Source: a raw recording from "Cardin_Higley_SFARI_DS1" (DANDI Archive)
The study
MeCP2 regulates gene expression; its loss causes Rett syndrome and its excess causes MECP2 duplication syndrome. The authors used widefield calcium imaging in awake, head-fixed mice to compare large-scale neocortical activity in control, MeCP2 knock-down and MeCP2 overexpression animals.

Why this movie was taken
It is one of many recordings for that comparison, from male mouse 404 (CRISPR MeCP2 overexpression), and was not chosen for what it shows. The dorsal neocortex, both hemispheres, is seen from above. GCaMP brightens with pooled neural activity; each pixel pools many cells. The authors corrected for blood flow, but changes along the midline and rear veins are likely residual blood signal, and mottling is noise. Left: fluorescence, fixed contrast. Right: dF/F against each pixel's mean in this clip, -3.6% (black) to +3.0% (white), smoothed, with dim and noisy pixels damped. It shows 0 to 59.7 s in 200 frames, 0.3 s apart, each averaging 3 raw frames, so faster events are blurred. Scale and orientation are not recorded; motion and bleaching were not corrected for this clip. No stimulus is listed. Wheel speed (2 s means) was mostly 15-40 cm/s, but 0 from 40 to 48 s; face movement was also recorded.

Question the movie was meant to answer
How does activity across the dorsal neocortex vary over this minute, where, and does it relate to running or face movement?

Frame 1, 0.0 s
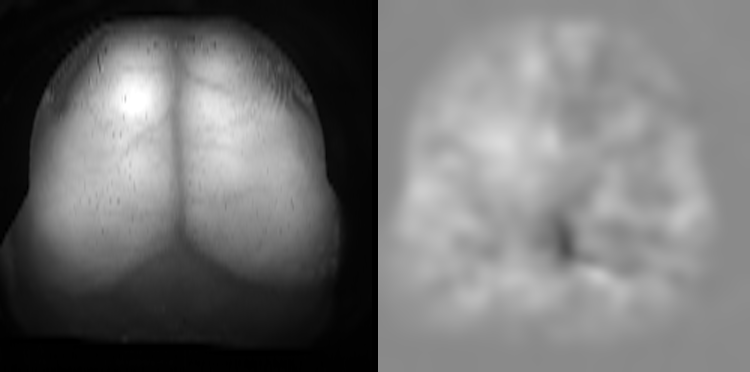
The dorsal neocortex of an awake, head-fixed mouse is seen here from above, its two hemispheres meeting at the midline. They diverge at what is probably the rear, where the superior sagittal sinus should split into the transverse sinuses. When neurons fire, calcium enters and GCaMP brightens, so each patch reports summed activity of many cell bodies, dendrites and axons. In other mice, locomotion and facial movement accompany arousal, when neuromodulators such as acetylcholine and noradrenaline, together with thalamic and motor input, shift activity across much of cortex. This mouse overexpresses MeCP2, but one clip without a control cannot show what that changes. The minute instead offers running with one pause, at 40 to 48 s, to compare.

The cortex starts close to its own average for the minute, with most areas slightly above it. The rise is patchy and somewhat stronger in the fronto-central part of one hemisphere, probably over motor and somatosensory areas, a modest asymmetry that one frame cannot separate from noise. The strong fluorescence spot in that hemisphere's frontal cortex probably reflects uneven expression or illumination, as it has no matching dF/F peak. The sharp dark patch at the rear midline, with a bright streak beside it, follows the venous sinuses, so it is likelier residual blood signal or slight brain movement than neuronal silence.

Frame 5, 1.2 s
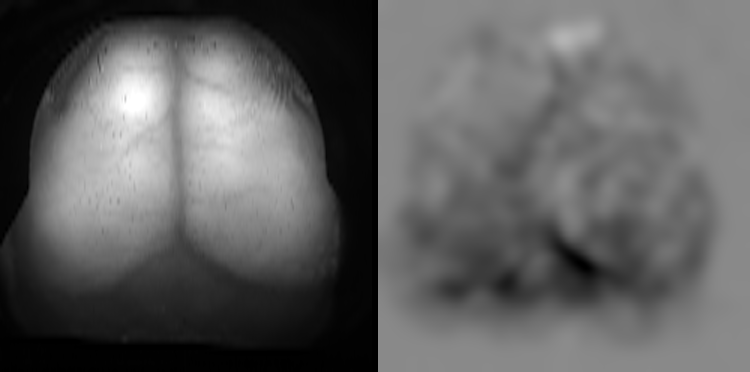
Activity across both hemispheres probably rises together and then falls within about a second, although part of the swing may be vascular. Most of the cortex is modestly above its average at 0.3 to 0.6 s, drops by 0.9 s and is below average at 1.2 s, most clearly toward the rear, probably over visual and neighbouring areas. A shared drop in neuronal firing could do this, since GCaMP dims over a few tenths of a second as calcium is cleared.

The venous sinuses swing the same way but further, bright at 0.3 s and dark by 1.2 s. That is quick for blood flow following neural activity, so venous pressure or brain movement during running is a likelier cause, and the rear cortex may share it. A small patch at the front midline stays bright as the rest falls, but veins there make it ambiguous. The earlier fronto-central asymmetry does not persist, so it was brief or noise. The 2 s wheel averages cannot tie this swing to a change in running.

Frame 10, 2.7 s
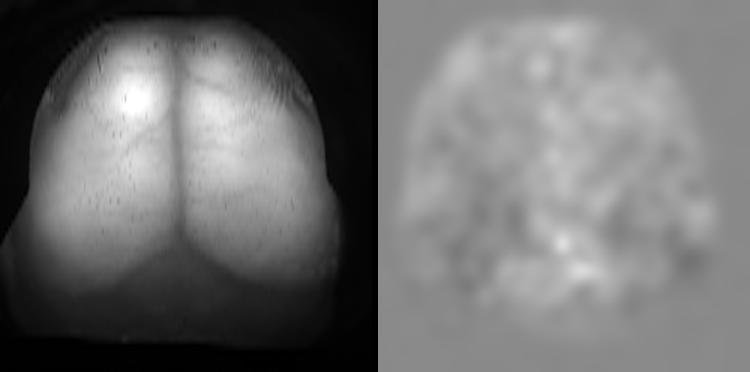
Neurons across both hemispheres probably become more active together again: the cortex stays below its average until about 1.8 s, then climbs over roughly a second to slightly above it in most areas by 2.7 s. The rise is uneven. The medial cortex of one hemisphere leads, while the posterior cortex of the hemisphere with the strong frontal spot is still low at 2.4 s and only near average at 2.7 s. Such a shared swing fits a common drive, perhaps arousal-related neuromodulation or thalamic input, but it is only about 1-2% and could be partly vascular.

The rear venous sinuses behave differently, flickering between dark and near-average or bright from frame to frame. Pulsation, breathing or stride-linked brain movement, undersampled here, could do that. The steadier recovery away from the veins makes a neuronal contribution there more plausible, although the rear midline peak remains suspect. With the animal running throughout, locomotion alone does not explain the swing.

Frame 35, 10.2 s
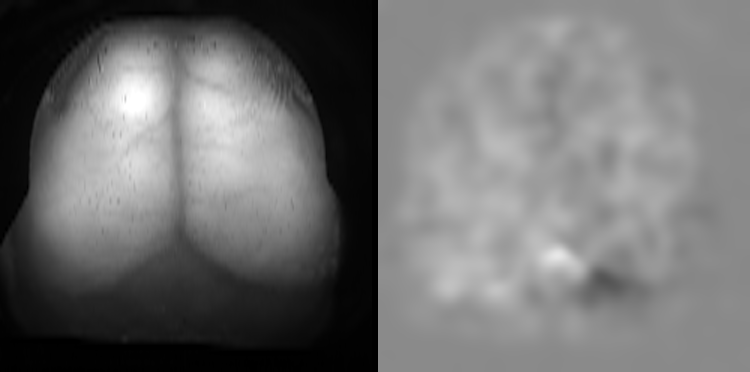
Neurons across both hemispheres probably become modestly more active together for about three seconds, then settle back while the mouse keeps running. From about 4.8 to 8.1 s frontal, central and posterior cortex average roughly 0.7-1% above their mean, the longest raised spell so far; by 10.2 s most areas are only about 0.5% high. Running at about 30 cm/s and facial movement hardly change between 4 and 8 s, so neither marks this rise, and running at this pace does not hold activity at one level. A slow shift in arousal or thalamic drive could produce it, but that is a guess.

The largest swings trace the venous sinuses: dark along the transverse branches from 3.0 to 4.5 s, strongly bright at their junction from 6.3 to 7.2 s and again at 7.8 s, and dark at 9.0 s. Changing blood volume alters light absorption, so venous pressure shifts from breathing or body-muscle effort probably contribute. The cortex is already raised from 4.8 to 6.0 s while the junction is still at or below average, which favours a neuronal part in the rise.

Posterior cortex partly follows the sinuses, about 1% low from 3.3 to 4.2 s and highest near 6.9 s, so neuronal activity there cannot be cleanly separated from blood. This weakens my earlier reading of a medial lead, since that strip borders the sagittal sinus.

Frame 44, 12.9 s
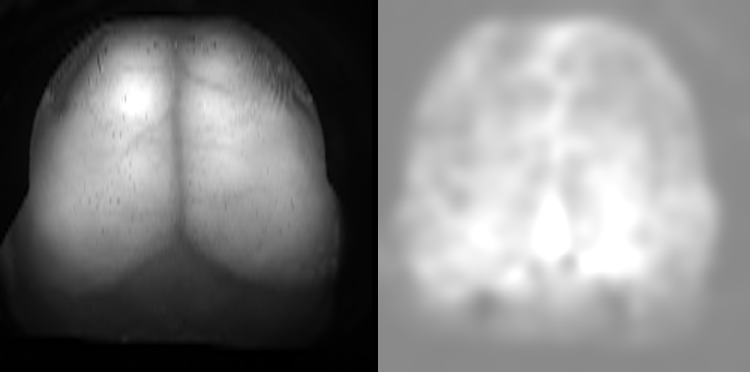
Neurons across both hemispheres probably become more active together, in the strongest cortex-wide rise so far. Most cortex sits slightly below its average from 11.4 to 12.0 s, is about 1% above it by 12.3 to 12.6 s, and reaches roughly 1.5-3% above by 12.9 s. Posterior cortex rises most, probably over visual and neighbouring areas, with only a slightly larger peak in the hemisphere without the frontal spot; frontal cortex rises less.

The venous junction turns strongly dark at 12.0 s, flips to strongly bright at 12.3 s as the cortex first rises, and is dark again at 12.6 s while the cortex stays raised. The first step is therefore shared with the vein, but the mismatch at 12.6 s favours a neuronal contribution over one shared blood signal. By 12.9 s the rear midline is saturated too, so the posterior peak may be inflated by blood or brain movement. A briefer posterior rise at 10.8 s includes the sinus junction and is equally ambiguous.

A pulse of arousal could recruit cortex this broadly. The 2 s records show slower running (25 cm/s) and only slightly more facial movement than in the preceding 2 s, so neither behaviour clearly marks it.

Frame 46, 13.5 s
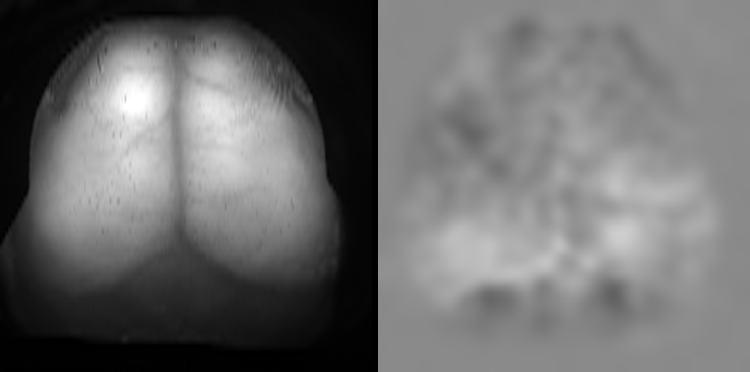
The cortex-wide pulse of activity ends within about 0.6 s, with frontal areas falling first and posterior areas last. By 13.2 s frontal cortex has lost nearly half of its rise and central cortex about a quarter to a third, while posterior cortex in both hemispheres is still about 2% or more above average. By 13.5 s the front is at or slightly below average, and a rise of roughly 1% remains on both sides, probably over visual cortex, plus a lateral band in the hemisphere without the frontal spot. As firing subsides, neurons clear calcium over a few tenths of a second, so this pace suits a brief shared drive.

The rear midline peak, still saturated at 13.2 s, has collapsed by 13.5 s, and the transverse sinuses are dark while the cortex just ahead stays raised. This supports a neuronal part in the posterior rise, though blood probably inflated its peak. Since the pulse comes and goes within about a second during continued running, sustained locomotion alone does not explain it.

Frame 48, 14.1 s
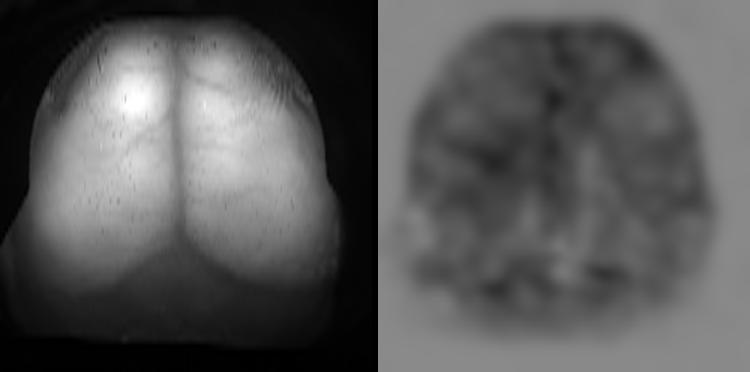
After the pulse, neurons across both hemispheres probably quieten together, carrying the cortex from near its average to roughly 1-2% below it in 0.6 s. The front again leads: at 13.8 s frontal cortex is about 1% low while posterior cortex is only about 0.6% low, and by 14.1 s the posterior areas have followed. The deepest dip away from the midline is in central cortex of the hemisphere with the frontal spot, probably somatosensory.

A pause in shared excitatory drive could produce this undershoot. Blood is a serious alternative: in other mice, flow rises about a second after activity, and the added haemoglobin absorbs light, so an imperfect correction would darken the cortex at about this delay. The sinus junction turns strongly dark at 13.8 s and partly recovers by 14.1 s, but the midline sinus and the rear transverse branches keep darkening in step with the cortex, so the large veins do not separate the two explanations here.

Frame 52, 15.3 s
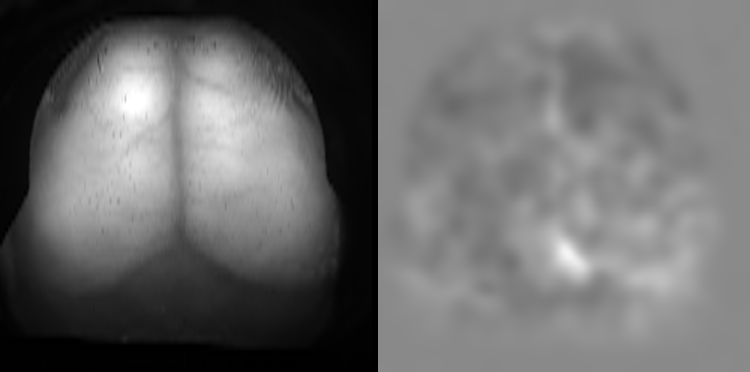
Neurons across both hemispheres probably resume firing together after the lull: most cortex bottoms out at about 1.5-2% below average at 14.4 s, is still low at 14.7 s, and is back near average by 15.0 s. Central and posterior areas lead and frontal cortex lags. A central rise in the hemisphere without the frontal spot, likely over somatosensory cortex, has mostly faded by 15.3 s, so it was brief or noise. Its counterpart in the other hemisphere stays lowest through 14.7 s, so that local dip was probably more than flicker.

The blood response to a brief pulse usually takes a few seconds to wane, so this quick return weakens my delayed-flow explanation for the dip. Venous pressure or brain movement remains possible: the transverse sinuses darken sharply with the trough, and a bright streak builds at their junction by 15.3 s while most cortex stays level. Running continues throughout, so locomotion alone does not explain the cycle.

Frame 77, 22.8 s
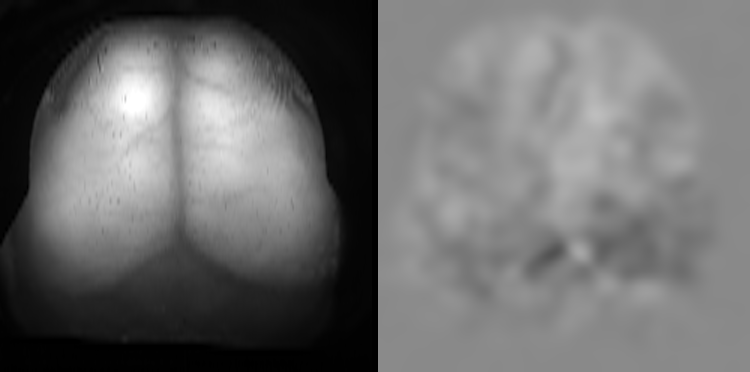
Neurons across both hemispheres probably share two modest rises as running continues, and frontal and posterior cortex then drift briefly apart. Most cortex is about 0.5-1% low at 16.5 s, roughly 0.5-1% high from 16.8 to 17.4 s, and near or slightly below average until 19.5 s. It then rises abruptly to about 1% above average at 19.8 to 20.1 s and falls back by 21.3 s. From 21.6 to 22.2 s posterior cortex on both sides, probably visual, is about 1% low while frontal cortex is only slightly low; by 22.5 to 22.8 s the front is about 0.5-1% high and posterior cortex of the hemisphere without the frontal spot still about 0.5% low. Visual areas may briefly receive less drive than motor areas.

The sinuses do not separate neurons from blood in the larger rise: at 19.8 and 20.1 s the junction, midline and transverse branches all brighten with the cortex, and the dark junction at 20.4 s is a single-frame flicker. The frontal-posterior split is better evidence for a real regional difference, because the rear sinuses stay mostly close to average through it. Facial movement and running speed vary over these seconds, but their 2 s averages cannot be matched to rises this brief.

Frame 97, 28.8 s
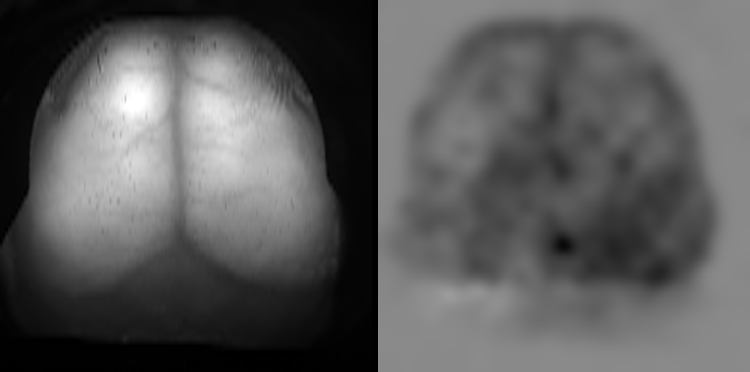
Neurons across both hemispheres probably quieten together twice in this interval, about 3 s apart, with activity recovering between. Most cortex is modestly above average at 24.3 to 24.9 s, about 1-2% below at 25.8 s away from the front, near average by 26.7 s, slightly above at 27.9 s, and low again in a single 0.3 s step at 28.5 s, still low at 28.8 s. Posterior cortex, probably visual, falls furthest both times: on both sides at first, then mainly in the hemisphere without the frontal spot. Its low at 22.8 s had reversed by 23.7 s, so the frontal-posterior split I noted was short-lived.

A brief withdrawal of shared thalamic or neuromodulatory drive could produce such dips. Between 24 and 28 s the mouse runs at its slowest pace so far, 15-20 cm/s, while facial movement reaches its highest 2 s average so far, yet the cortex averages close to its mean from 24 to 28 s, so neither behaviour sets a lasting level.

The first dip is shared with the veins: the rear sinuses reach about -2% at 25.8 s, and the junction is darkest at 26.1 s. The junction is dark again at 26.7 s, when most cortex has recovered, which argues against one blood signal driving everything. At 28.8 s the midline and the cortical rim darken too, so blood volume or brain movement probably deepens that dip.

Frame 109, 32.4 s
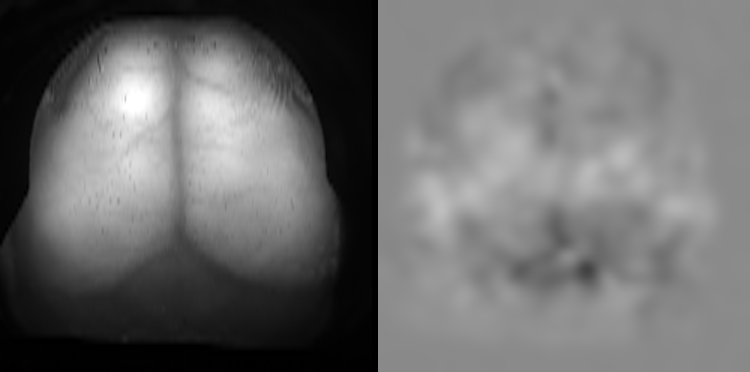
Neurons across both hemispheres probably stay less active than average through most of this interval, with one further dip, although the mouse runs at about 35-39 cm/s. Recovery by 29.4 s is partial: the hemisphere with the frontal spot is near average, but the other is still about 0.5-1% low. Both sides then fall to about 1.2-1.7% below average at 30.3 s and are within about 0.5% of it, mostly below, by 31.2 s. At 30.6 s the low lingers in posterior cortex of the hemisphere without the frontal spot and along that side's rim, as at 28.8 s. That repetition suggests uneven blood volume or brain movement contributes, so the lopsidedness may not be visual cortex losing drive, as I implied at 22.8 s.

A spell of fast running with a slightly low cortex is further evidence that speed does not set the level of activity here. Facial movement is ordinary throughout.

At 32.4 s, central and lateral cortex on both sides are about 0.3-0.8% above average, probably over somatosensory and neighbouring areas, while frontal cortex is near average and medial posterior cortex slightly low. Shared sensory input from limbs or whiskers, or callosal coupling, could produce this rough symmetry, but central cortex was below average 0.3 s earlier, so it may be noise.

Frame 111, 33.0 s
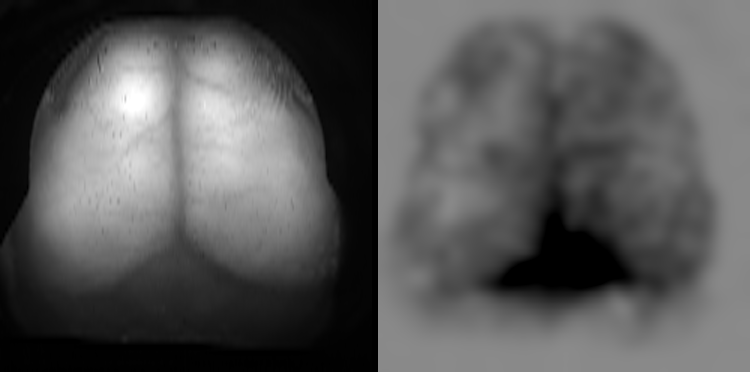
Blood or brain movement probably dominates this interval, with a venous swing starting at the rear and darkening nearly the whole cortex within 0.6 s. The sinus junction and its transverse branches fall first, at 32.7 s, when most cortex is still near or slightly below average. By 33.0 s the junction and the tissue between the branches are saturated dark, the midline is dark along its length, and most cortex is roughly 1-1.5% low. A surge in venous pressure from muscle effort could swell these veins and absorb more light; a small brain shift could do the same.

Neurons may also be quieting together, since the central activation of 32.4 s has largely faded by 32.7 s, before the broad darkening. That pattern was therefore brief or noise. A posterior-central patch in the hemisphere with the frontal spot stays closer to average, so the drop is uneven. The mouse is still running, so this is not the recorded pause.

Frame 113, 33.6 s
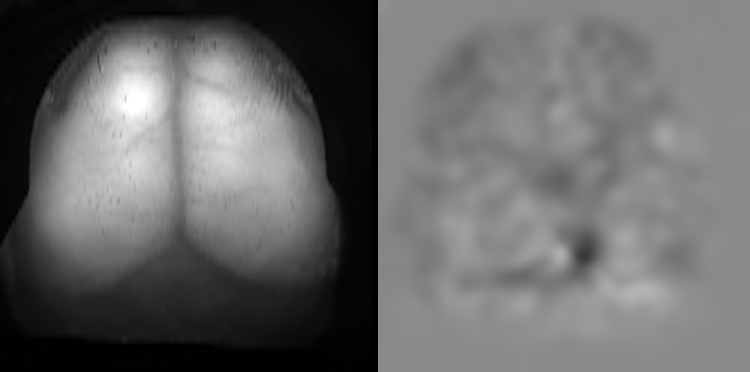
The venous disturbance reverses within about 0.3 s, and neuronal activity across most of the cortex is left close to its average. By 33.3 s the sinus junction has gone from saturated dark to only about 1% low, and frontal, central and posterior cortex have lost most of their deficit with it. Because vein and cortex recover together this fast, a brief venous pressure pulse or brain movement explains the darkening better than a slow change in blood volume, and the case for neurons quieting at 33.0 s is weaker. A quick return of firing could still contribute to the cortical part.

What remains at the junction, most clearly at 33.6 s, is a bright spot beside a dark one, as a vein edge displaced slightly sideways would produce. The head as a whole does not shift measurably, so this would need the vein or the brain beneath the skull to move locally; unequal filling of the two sinus branches is an equally good guess. By 33.6 s posterior cortex is within about 0.2% of average and the frontal edges slightly below, a difference too small to call regional activation. Running continues.

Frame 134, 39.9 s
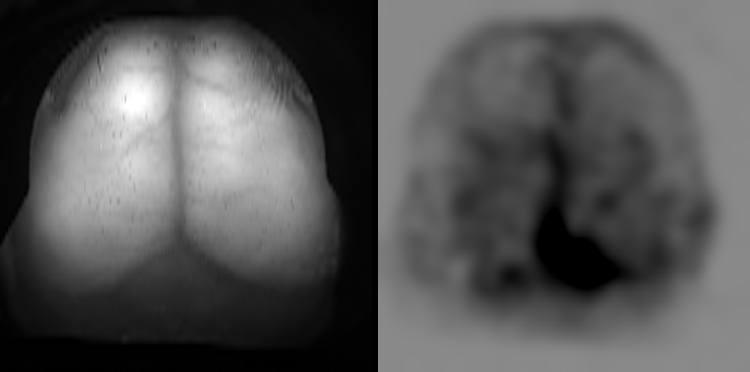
Neurons may be quieting as the mouse comes to its stop, but a venous swing shared with the cortex makes the size of that change uncertain. Between 39.3 and 39.9 s the cortex goes from near its average to about 1-2% low almost everywhere, the broadest darkening so far. The sinus junction and the transverse branch behind the hemisphere without the frontal spot saturate dark, and the midline darkens along its length; the junction leads, already about 2.4% low at 39.6 s. As at 33.0 s, swollen veins would fit; stopping can change posture, muscle effort and venous pressure. Falling arousal or motor drive could add a real loss of firing. Central and posterior cortex fall furthest on both sides, by about 2%, and frontal cortex is spared most. The mouse is already slowing, with 17 cm/s averaged from 38 to 40 s, so the drop falls at or just before standstill, but the 2 s averages cannot show which comes first.

Before this, during running, activity showed no lasting trend: the hemisphere with the frontal spot was about 1% low near 35.1 s while posterior cortex opposite was slightly raised, most cortex rose by about 1% at 36.9 s, and central and lateral cortex were about 1% low at 37.8 s, when the sinuses were bright.

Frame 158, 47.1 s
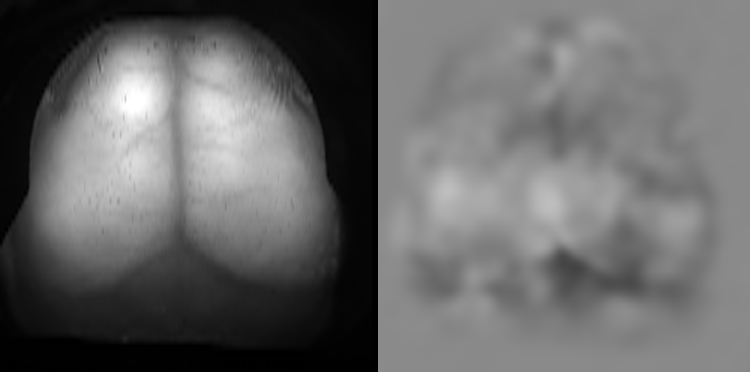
Neurons in central and posterior cortex probably fire less through most of the pause, the longest-lasting change so far. After a partial rebound at 40.5 s, both hemispheres stay about 1.5-2% low there from 41.1 to 44.4 s, while frontal cortex is less affected, mostly 0.3-1% low. At 44.7 to 45.6 s nearly the whole cortex sinks to about 2-3% below average, the deepest low so far, then largely recovers by 46.2 s. By 47.1 s central and posterior cortex are back at average, slightly above it in patches.

The mouse is not only still: facial movement falls to 17 on its 0-100 scale from 40 to 44 s and to 11, its lowest so far, from 44 to 46 s, when the cortex is lowest. In other mice, membrane potential over limb motor cortex rises with running speed and that over barrel cortex falls [PMC5883328], so losing movement-related drive could lower central areas here, but the areas are not mapped.

Blood still confounds this. The junction, midline and transverse branches darken with the cortex, most strongly in the deepest low. With the body and face so quiet, muscle straining is a less likely cause of that venous change; relaxed, dilated vessels at low arousal would absorb more light and could deepen a real fall in firing.

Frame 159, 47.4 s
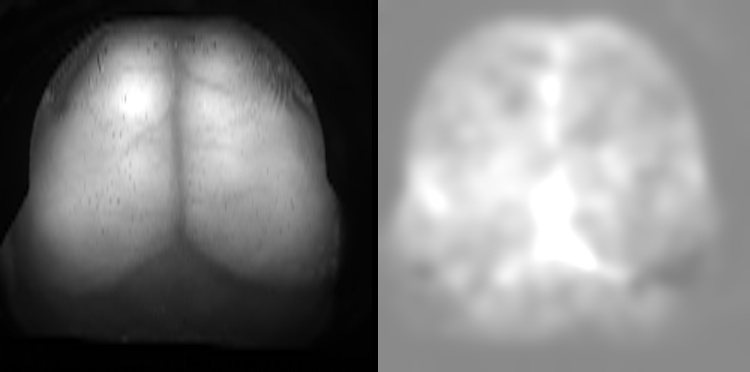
Neurons across both hemispheres probably become more active together before the mouse starts to run, but blood clearly inflates the rise. Within 0.3 s, most cortex goes from near its average to roughly 1-2.5% above it. Central and lateral cortex of the hemisphere with the frontal spot, probably somatosensory, rises most, while the rear lateral corner of the other hemisphere stays near average. Wheel speed averages zero from 46 to 48 s, so this precedes any substantial running, whereas facial movement in the same 2 s returns from its low of 11 to 30, its level during running. In other mice, whisker-pad movement commonly precedes walking by seconds, and cholinergic and noradrenergic axons across dorsal cortex follow both [PMC10238096], so an arousal surge with facial movement would fit. The 2 s averages cannot show whether the face moved first.

The sinus junction flips from dark to saturated bright, the midline brightens along its length, and tissue behind the sinuses rises too. Veins emptying as posture or muscle effort changes would absorb less light, the reverse of 33.0 and 39.9 s. Cortex expressing an inert fluorescent protein also brightens by about 1% when mice start to run [PMC12119086], so part of such a rise need not be neuronal.

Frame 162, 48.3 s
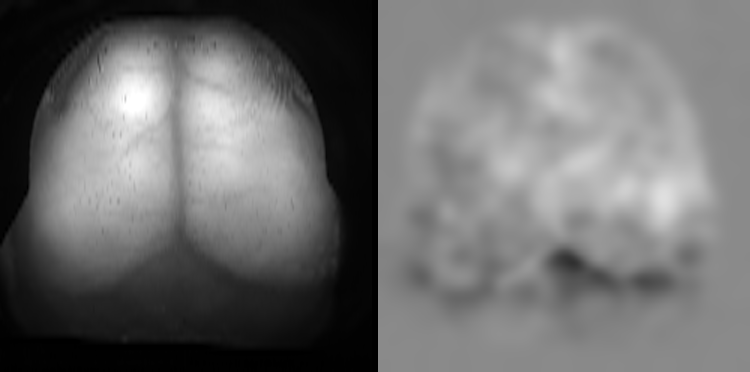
Neurons across both hemispheres probably share a brief pulse of activity as the pause ends. Most cortex is about 1.5-3% above average at 47.7 s, with a peak in central cortex of the hemisphere with the frontal spot, probably somatosensory. It loses much of that by 48.0 s; by 48.3 s the lateral and posterior areas of that hemisphere are back at average, while central cortex and much of the other hemisphere are still up to about 1% high. The rear edge of the sinus junction has already turned dark while the cortex peaks, so one shared blood signal cannot explain everything, though the midline is still saturated and inflated. The peak falls while the wheel still averages zero, so it comes before sustained running; an arousal surge or movement preparation, with the returning facial movement, would fit.

Posterolateral cortex of the other hemisphere outlasts the pulse, strong from 47.7 to 48.0 s and still about 2% high at 48.3 s. A lateral band opposite, already bright at 47.4 s, fades by 48.0 s. Whisker or auditory input could prolong firing there, but the area is unidentified and brain movement remains possible. The junction and that side's transverse sinus stay dark.

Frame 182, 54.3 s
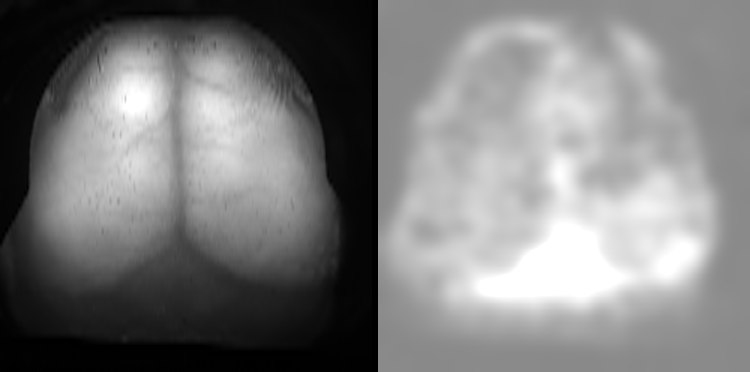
As running resumes, neurons across both hemispheres probably rise and fall together over one to three seconds, with posterior cortex keeping a raised average, while the rear venous sinuses shift to a brighter state. Most cortex is about 1-2.5% above average at 48.9 to 49.2 s, slightly low frontally at 50.4 to 50.7 s, about 1-2% high from 51.6 to 52.2 s, and high again at 54.3 s. At the low near 53.1 s frontal and medial cortex is about 0.5% below average but posterior cortex only returns to it. Posterior cortex therefore averages close to 1% high from 50 to 54.3 s, frontal cortex close to zero, at running speeds of 34-41 cm/s with ordinary facial movement. The frontal low occurs while the junction is strongly bright, so venous signal alone does not set frontal activity.

The junction, dark through the pause until 47.1 s, is strongly bright from 48.6 s apart from short lapses at 49.2 and 51.0 s, and stays near saturation from 51.6 s. Lower venous volume would do this, and in other mice cortex expressing an inert fluorescent protein also brightens at running onset [PMC12119086], so the raised posterior level next to the sinus is not safely neuronal. Midbrain activity behind the junction is less likely.

At 54.3 s, posterior and posterolateral cortex of the hemisphere without the frontal spot rises about 2-3%, perhaps from visual or auditory drive, but the midline and cortical rim brighten too, so blood or movement inflates it.

